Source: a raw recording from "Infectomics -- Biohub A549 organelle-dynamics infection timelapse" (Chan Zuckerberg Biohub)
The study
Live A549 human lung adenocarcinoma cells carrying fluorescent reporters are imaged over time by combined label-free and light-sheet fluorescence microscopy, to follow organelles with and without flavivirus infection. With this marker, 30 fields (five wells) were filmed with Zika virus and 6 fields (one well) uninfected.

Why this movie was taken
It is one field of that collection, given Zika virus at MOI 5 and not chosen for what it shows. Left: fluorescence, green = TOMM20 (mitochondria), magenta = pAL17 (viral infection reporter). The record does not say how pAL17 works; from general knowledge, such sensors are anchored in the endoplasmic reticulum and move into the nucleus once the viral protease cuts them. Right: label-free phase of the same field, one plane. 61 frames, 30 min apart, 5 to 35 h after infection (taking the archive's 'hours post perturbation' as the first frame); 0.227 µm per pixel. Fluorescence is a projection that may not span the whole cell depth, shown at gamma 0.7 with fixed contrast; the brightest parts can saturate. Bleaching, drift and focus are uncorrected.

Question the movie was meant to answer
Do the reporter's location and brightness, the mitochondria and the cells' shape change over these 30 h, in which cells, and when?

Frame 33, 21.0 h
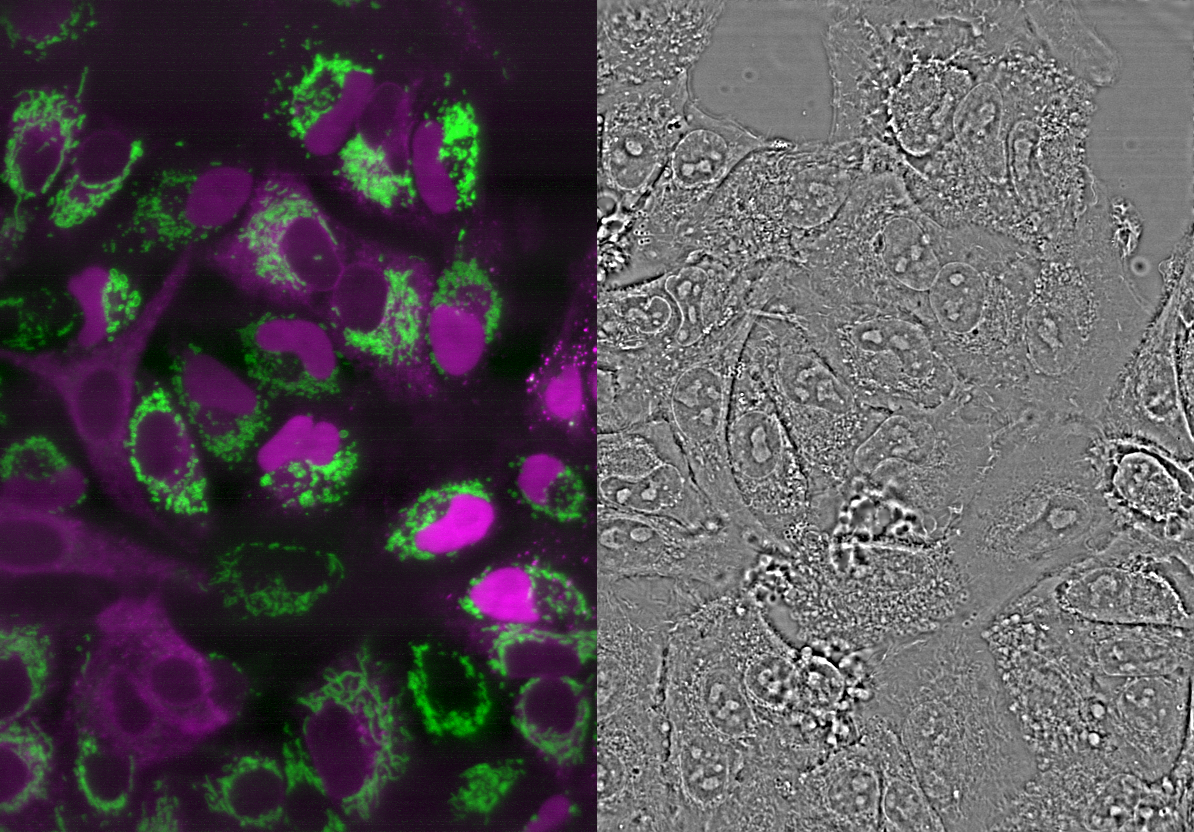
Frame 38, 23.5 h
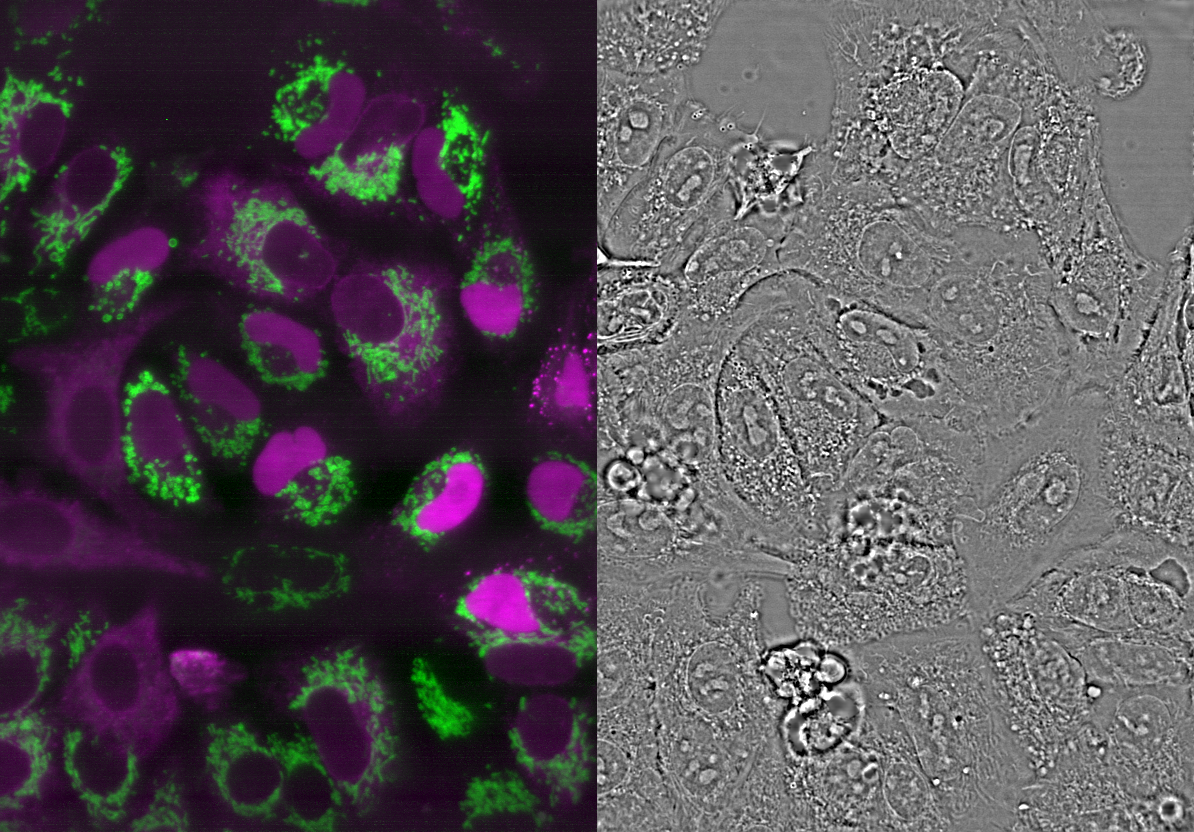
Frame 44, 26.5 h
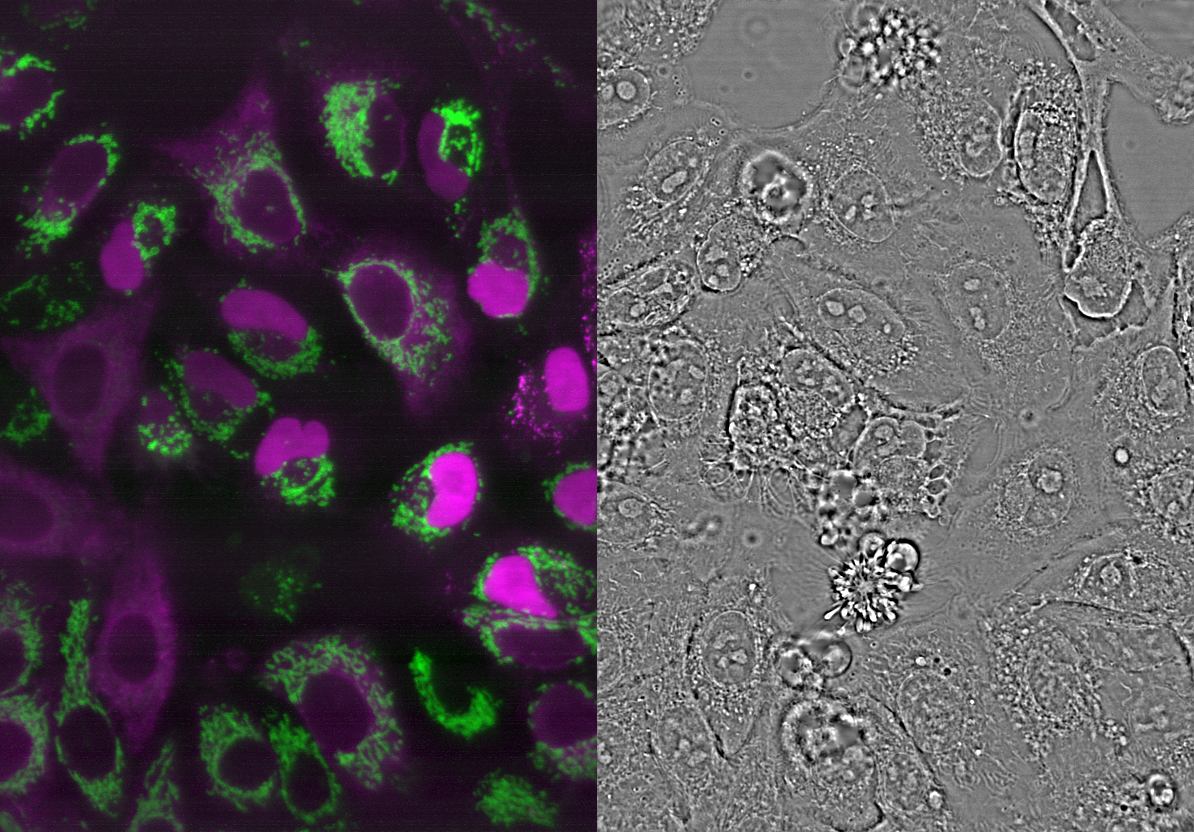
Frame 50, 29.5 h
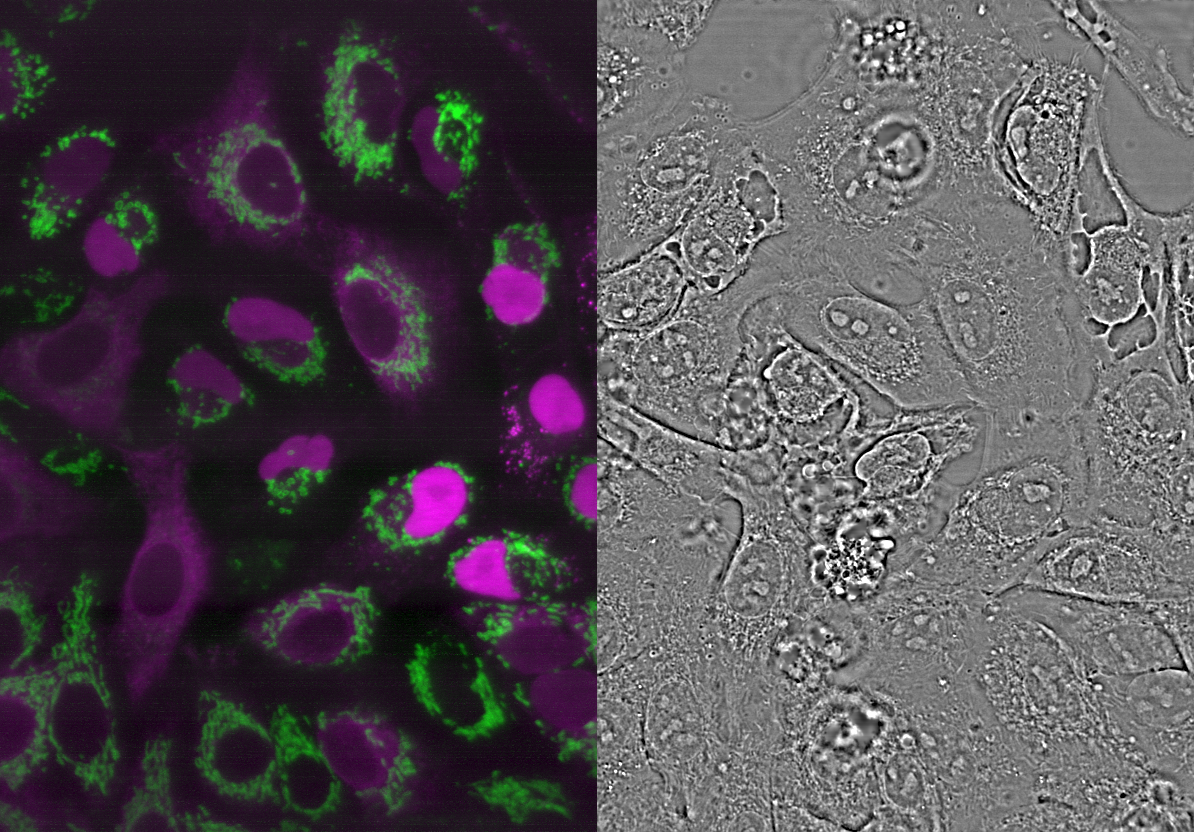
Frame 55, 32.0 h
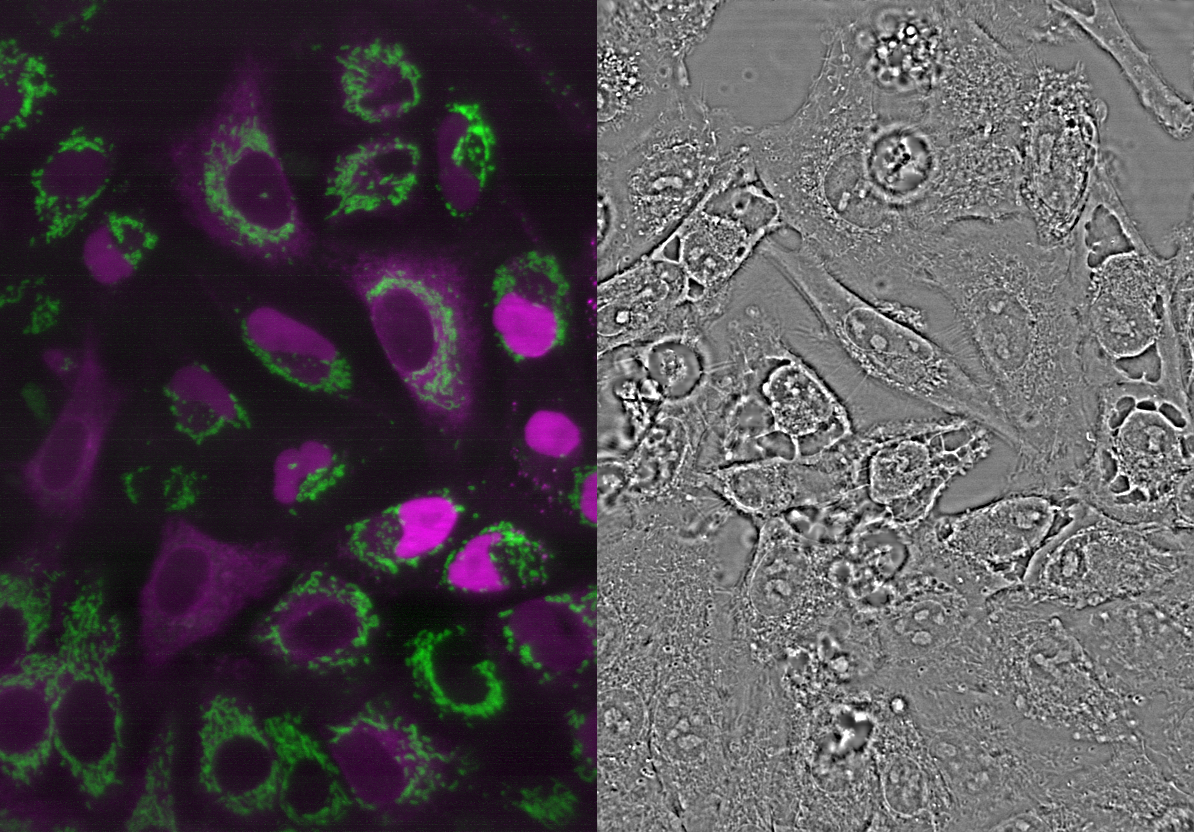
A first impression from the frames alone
One pAL17-free zone per cell, rimmed by mitochondria, dents the nucleus about ten hours after reporter import begins. Seen: each of these cells develops one zone next to the nucleus, rimmed by short mitochondria with a few inside, and the nucleus flattens or becomes a kidney against it. Nuclear pAL17 begins rising at about 9-13 h, while clear indentation appears only at about 19.5-23 h. Known (see notes): Zika gathers ER into large juxtanuclear compartments. Inference: the lag may be the time between early protease activity and bulk ER remodelling, giving a live two-step infection clock in single cells. No ER or viral marker proves what the zone is.

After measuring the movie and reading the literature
Zika-infected cells grow a zone beside the nucleus
In some Zika-infected lung cells whose infection sensor has moved into the nucleus, a pocket edged by mitochondria forms beside the nucleus and may dent it hours later; this looks like the virus-making compartment already described for Zika, and the delay varies too much to be a ten-hour clock.

Two things were not tested: no ER or viral marker shows what the pocket is, and nuclear shape could not be measured in uninfected cells. The account below is limited by both.

A Zika-infected cell builds new virus in membrane drawn from its endoplasmic reticulum, usually gathered beside the nucleus. The first reader saw, in cells whose sensor had entered the nucleus, a pocket edged by mitochondria with the nucleus bent around it, and proposed a ten-hour infection clock.

The pocket is real. In the main field it is clear in several sensor-positive cells from about 18.5-22.5 h and lasts to 35 h. In shuffled mitochondria-only crops at 24.5 h I scored a definite zone in 11 of 27 sensor-positive infected cells and 0 of 27 uninfected cells. Seven of the 11 come from the main field, where cells were picked for the finding; elsewhere it is 4 of 19, in wells B4 and B2 but not A4. I had already seen the movies, and the controls are one well. Projection is unlikely to create a hollow that persists and moves with its cell, but a tilting nucleus can change its outline.

The dent is weaker. Uninfected nuclei are also notched against dense mitochondria, the mid-cluster nucleus was bent before its zone appeared, and one cell with a clear zone was never dented. That the zone lacks pAL17 says little, because perinuclear sensor signal is low everywhere by then.

The clock does not hold. Import crossed my threshold at 9.5-13.5 h in eight cells. A sustained dent followed after 9.5 h in two, 16 h in one and 19.5 h in one; two were never dented and two could not be timed by the measure. By eye, two of these (including the 19.5 h cell) bend after about 8-9 h, so at most about 4 of 8 fit.

The best explanation is the known Zika viroplasm. Fixed-cell work describes a compact, usually toroidal compartment beside a bean-shaped nucleus, in 23% of infected cells at 12 h and 79% at 24 h (PMC8699624). Live ER imaging shows compartments rising from 16 h (PMC10754076). A similar sensor enters the nucleus from about 8 h in dengue (PMC9640912). Sensor first, compartment later follows from these. My lower frequency is a point against, or reflects a marker that reveals only large compartments. Golgi hollows, aggresome-like clustering and crowding remain partial rivals.

What is left is a variable delay in a few cells of one field. Adding an ER marker and measuring compartment area in every field would test it.

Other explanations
1. Ordinary Golgi/centrosome hollow beside a dented nucleus: about 7% for the zone. For: control nuclei are often notched and one control crop has a small hollow (crop 39). Against: 0/27 definite in controls. The published viroplasm also gathers around centrosome and Golgi (PMC8699624, PMC13517270).
2. Aggresome-like clustering of viral vesicles: about 10%, overlapping with the main explanation. For: described in A549 in the abstract of PMC13288479 (not opened). TOMM20 alone cannot separate it.
3. Cell shrinkage, crowding, dying: a contributor to some dents, about 35%. For: mid nuclear area falls from about 3260 px (frame 28) to 2000 (frame 61), and the bright pair is pressed together at frames 54-61 when R and L reach their lowest solidity. Against: zones appear hours earlier in uncrowded cells.
4. Projection or focus: under 5% for the zone, since it persists for many frames and moves with its cell. For dents more is possible: a projected outline changes when a nucleus tilts, so single-cell dent times are soft.

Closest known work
PMC8699624 (opened, passages): nearest. Same: one ER-derived compartment beside the nucleus, mainly toroidal, nucleus 'typically distorted into a concave bean-like shape'; 23% at 12 h, 79% at 24 h. Differs: fixed SNB19 cells with ER/viral markers in the passages read, no sensor and no per-cell delay.
PMC10754076 (opened, passages): live ER imaging in Zika-infected HeLa; compartments rise from 16 h and converge by about 28-32 h. Differs: no protease sensor or nuclear dents in the passages read.
PMC9640912 (opened, passages): ER-anchored protease sensor plus ER marker in live dengue-infected cells; nuclear signal from about 8 h, correlated with ER signal. Differs: dengue, ER intensity, not compartment or nuclear shape.
PMC13517270 (opened, passages): Zika NS3 alone builds a similar but less complete structure.
PMC10766649 (opened, passages): SUN2 in flavivirus replication; no nuclear dent in the passages read.
PMC13288479 and PMC7708840 (abstracts only): asymmetric vesicle clustering in A549; central ER tubular matrix.
Left as new: only the per-cell delay between sensor import and zone or dent, which is poorly determined here.

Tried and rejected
First tracking run ended with no output, cause not established; rewritten with cropping (18). Raw magenta masks took in cytoplasm and bleed-through, so green-subtracted magenta was used (24). Automatic zone index missed zones plain by eye and control nuclei segmented badly, so it was discarded and not used as a negative (28). Replaced by shuffled crops (34, 39). Solidity onset for upL (mask leak) and top (irregular throughout) rejected. An ER marker, viral marker and the remaining fields could not be tested. No claim is made from the phase panel.

